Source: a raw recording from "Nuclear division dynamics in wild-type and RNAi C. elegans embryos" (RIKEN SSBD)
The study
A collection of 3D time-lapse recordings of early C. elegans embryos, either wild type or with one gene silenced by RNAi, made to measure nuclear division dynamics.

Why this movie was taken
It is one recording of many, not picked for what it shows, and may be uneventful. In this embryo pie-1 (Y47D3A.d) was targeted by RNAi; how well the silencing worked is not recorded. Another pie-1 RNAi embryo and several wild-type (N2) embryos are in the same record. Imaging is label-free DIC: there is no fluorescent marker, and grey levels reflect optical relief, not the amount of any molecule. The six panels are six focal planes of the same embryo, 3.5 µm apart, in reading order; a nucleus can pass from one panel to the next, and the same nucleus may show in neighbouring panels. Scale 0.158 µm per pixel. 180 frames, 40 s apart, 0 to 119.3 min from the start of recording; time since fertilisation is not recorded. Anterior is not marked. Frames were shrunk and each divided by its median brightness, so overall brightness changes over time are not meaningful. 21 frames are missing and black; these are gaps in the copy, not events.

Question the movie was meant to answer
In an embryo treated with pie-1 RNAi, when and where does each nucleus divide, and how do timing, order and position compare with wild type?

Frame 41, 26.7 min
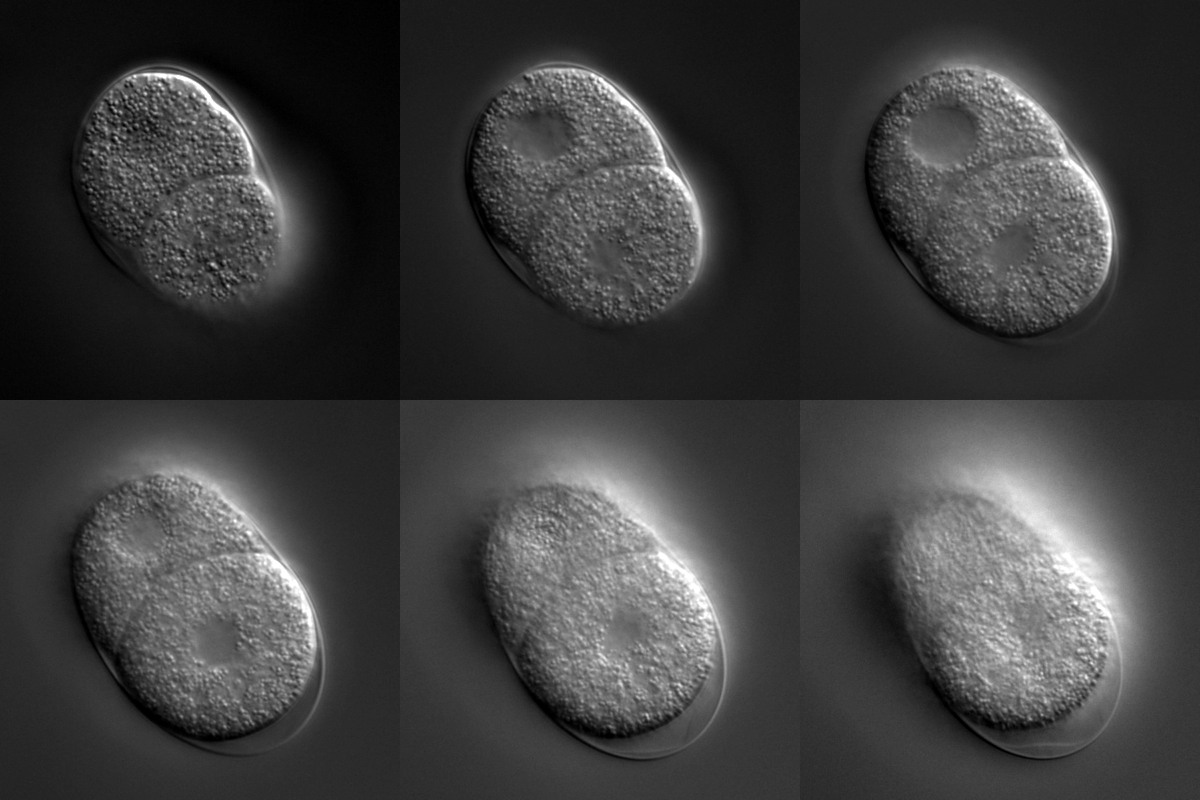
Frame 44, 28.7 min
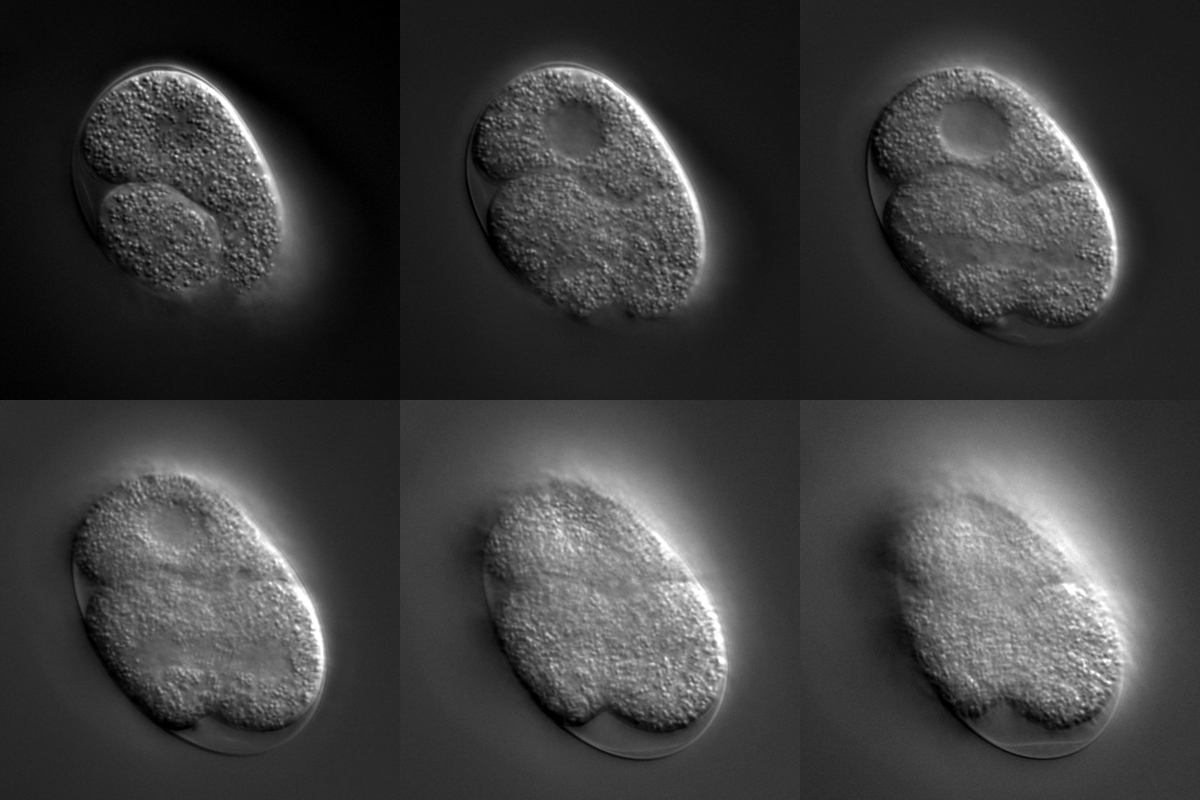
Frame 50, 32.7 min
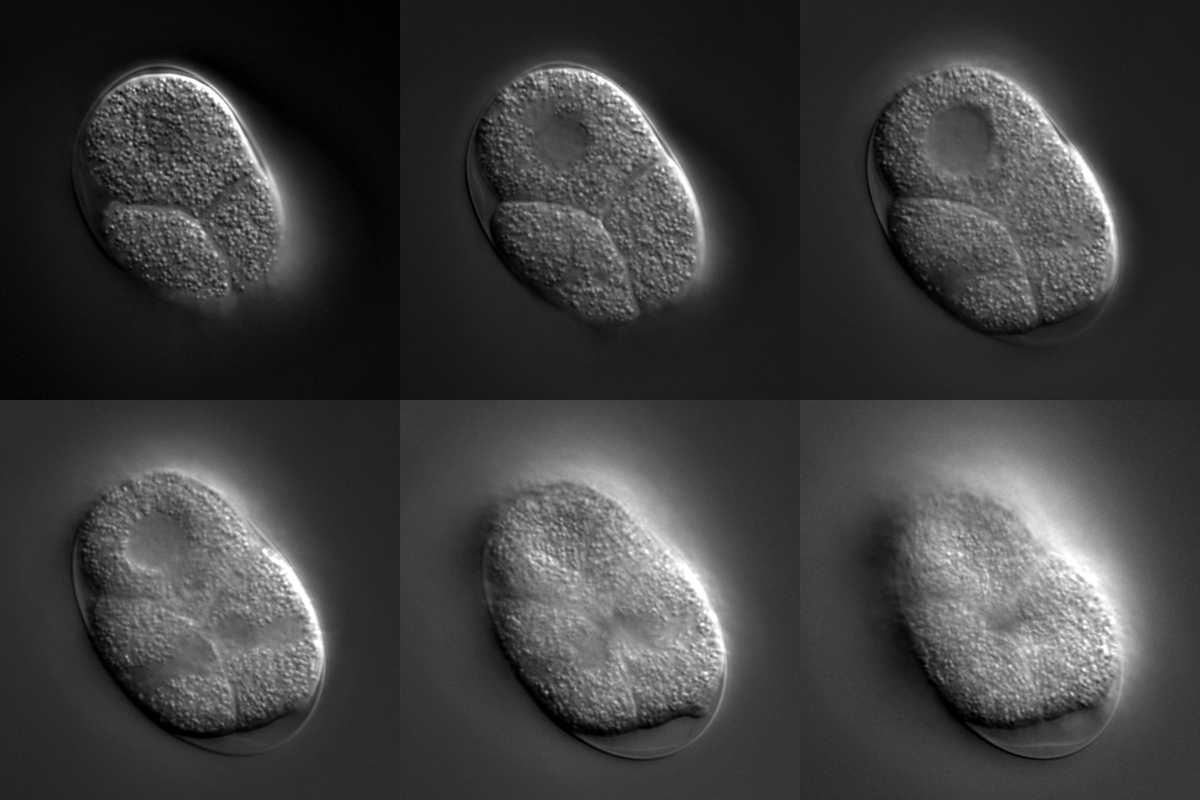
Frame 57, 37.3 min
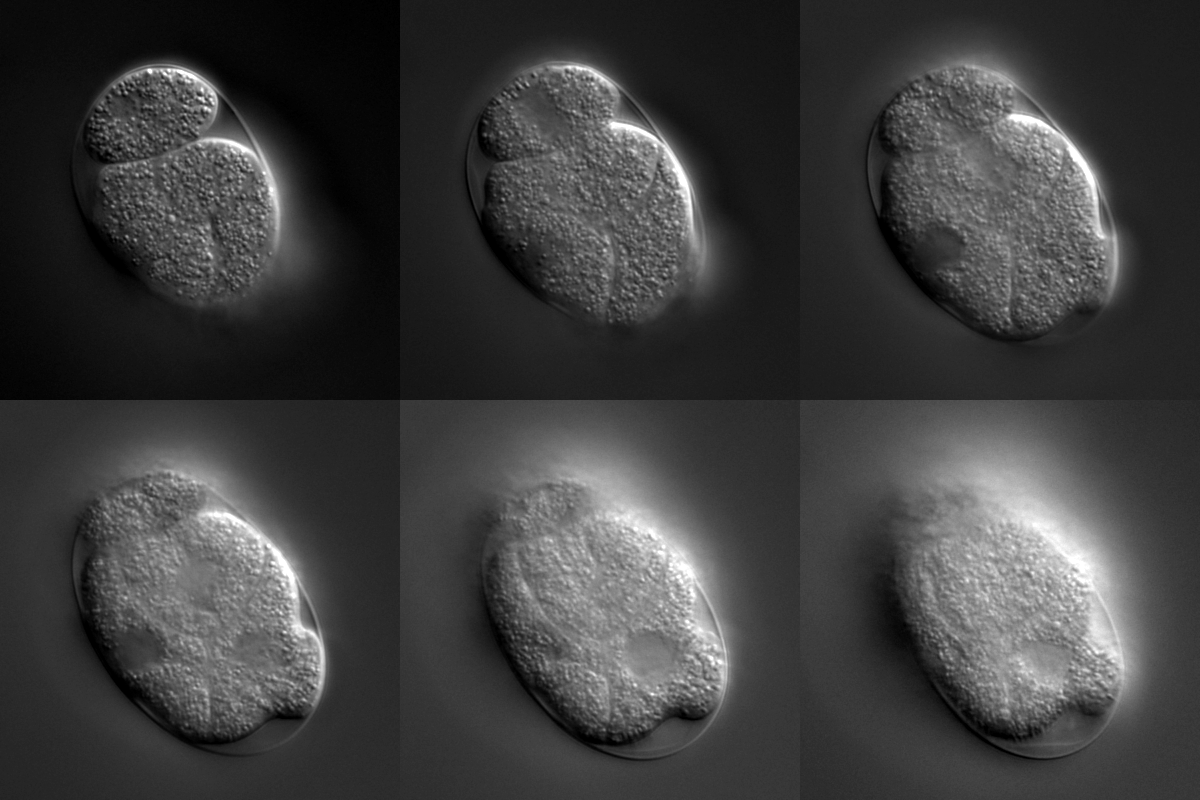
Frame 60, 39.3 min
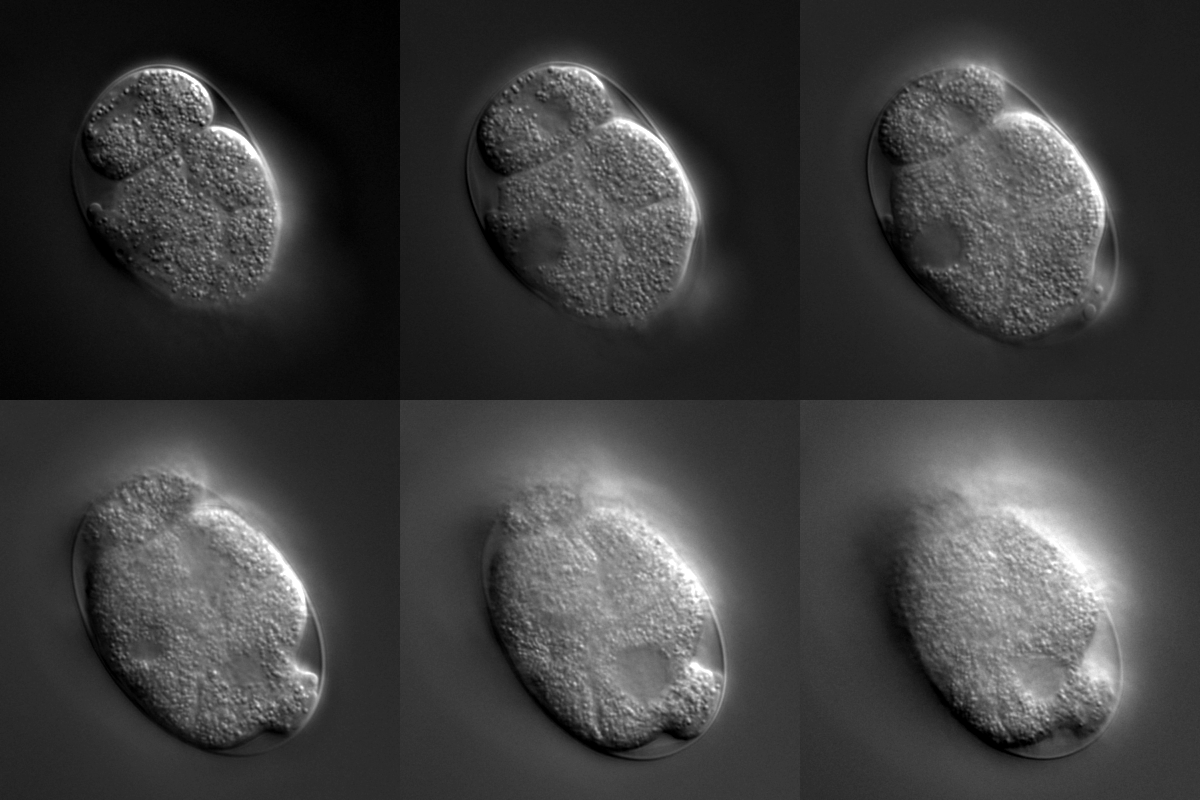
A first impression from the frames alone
P1 waits far longer behind AB than wild type, selectively extending the three-cell stage. Seen: AB's nucleus becomes ragged at 26.7 min, while P1 keeps a round, smooth nucleus until about 33.3 and loses it at about 34-34.7. The lag is 7-9 min, against 1-2 in N2 and about 2-3 in the pie-1 RNAi sibling. Known: the replication checkpoint preferentially lengthens P1's cycle. Inference: the disproportionate lag points to replication stress or altered maternal partitioning of cell-cycle regulators rather than uniform slowing. P1's size asymmetry looks normal, so gross polarity is not obviously disturbed.

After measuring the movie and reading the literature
P1 divides eight minutes after AB, not two
In one of two worm embryos given this RNAi treatment, the smaller cell of the two-cell stage divides about 8 minutes after its sister instead of the usual 2, because both cells, and the small one most of all, spend longer between divisions; the pattern resembles that of embryos that copy their DNA slowly, but the cause was not tested.

What cannot be tested comes first. These label-free films show no DNA synthesis, checkpoint activity, knockdown level or light dose, so the cause of the delay is inferred. The delay itself is seen in one of two pie-1 RNAi embryos and none of four wild types.

In wild type the large cell AB enters mitosis about two minutes before its smaller sister P1 (4 of 4). In this embryo the interval is about eight minutes. AB's nucleus turns ragged at frames 39-41 and AB furrows at 43-44; P1 keeps a sharp nucleus to 50-51, loses it at 52-53 and furrows at 55-56. The RNAi sibling gives 2.7-3 minutes, within scoring error of wild type. I scored these by eye, not blind. A texture trace agrees on the contrast: about 9.8 minutes here (upper bound), 2.8 in the sibling and 1.5-2.1 in three wild types; in the fourth it gave only 0.2 with a poorly placed box, so exact trace lags should not be trusted. Black frames, focus, frame scaling or sampling in six planes could shift an event by a frame or so, not by nine.

The delay is selective, but AB is slow too. From first furrow to envelope breakdown AB takes about 15.7 minutes against 10.7-11.7, and P1 about 23.3 against 12.5-13.7: a ratio of 1.49 against 1.17-1.19. Mitosis is not longer, which argues against cold. The AB daughters are slow again, about 24 minutes against roughly 13-14, coarsely sampled, with the sibling at 15.5.

This pattern is known. PMC5068962 calls a raised P1/AB interphase ratio characteristic of slower replication; in PMC2660272 div-1 embryos are delayed through ATL-1/CHK-1; in PMC5058509 hydroxyurea and ultraviolet delay P1 more than AB. Replication stress is therefore my best inference, at about 60%. Against it, those papers report first-cycle delay, which I could not show because the wild-type films start too late to compare, and the sibling is nearly normal. Damage peculiar to this embryo remains possible.

Whether PIE-1 loss is responsible is doubtful. From memory only, pie-1 has another sequence name (Y49E10.14), and clone Y47D3A contains replication genes. If Y47D3A.d is one of them, the movie is a textbook phenotype under a wrong label; my searches neither confirmed nor refuted this. The dsRNA sequence should be checked first.

The record reports no timings and its paper was not reachable. The observation is real; what remains new is only one embryo with this label showing a known pattern.

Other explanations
(1) Damage peculiar to this embryo (light, mounting, health). For: sibling nearly normal; UV delays P1 more than AB in PMC5058509. Against: mitosis brisk. Dose not recorded; untested. About 18%.
(2) Altered partitioning of mitotic activators (PLK-1, CDC-25, cyclin B3). For: would delay P1. Against: mere redistribution toward AB should not slow AB. Untested. About 12%.
(3) Low temperature/uniform slowing. Against: mitosis not longer, ratio changed (predicted lag 2.8 min). About 3%.
(4) PAR-like polarity change. Against: size asymmetry kept; polarity loss normally reduces asynchrony (established knowledge). About 2%.
(5) Artefact: black frames, focus, six-plane sampling, mis-scoring. Against: furrow and nucleus agree, 12 frames against 3. About 1%.
(6) Replication-independent role of PIE-1 in P1 timing. Against: sibling; no report found. About 3%.

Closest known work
Nearest: PMC5068962 (opened in passages): cdc-7 mutants delay P1 specifically and raise the P1/AB interphase ratio, called a characteristic feature of slower replication; it also cites P1 delay after GINS loss. Same measure and direction; differs in gene.
PMC2660272 (opened in passages): div-1 RNAi (DNA polymerase alpha subunit, as named in PMC5058509) and clk-2; P1 strongly delayed, delay suppressed by atl-1/chk-1 RNAi. Same pattern; genetic rescue there, none here; delay from the first cycle there, not shown here.
PMC5058509 (opened): HU and UV delay P1 more than AB, P0 most of these, P2 most at four cells. Same AB/P1 order; external stress, no pie-1.
Brauchle 2003, Encalada 2000, Benkemoun 2014: cited there, not opened (Benkemoun unavailable).
PMC8131105 (word search only): PIE-1; the words searched found nothing on division timing. PMC6288838 (abstract opening only): PIE-1 asymmetry.
Left as new: only that one embryo labelled pie-1 RNAi shows this known pattern.

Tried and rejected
Texture measure without brightness normalisation did not detect known NEBDs; dropped. Revised trace works in most movies but gives 0.2 min for 030203_01, against about 1.9 by eye. Uniform temperature scaling rejected by ratio and mitotic length. Swapped AB/P1 identity rejected: pronuclei meet at the upper-left (posterior) end (f6-8), where the smaller cell forms. P0 delay: not comparable. Identity of Y47D3A.d: not found.

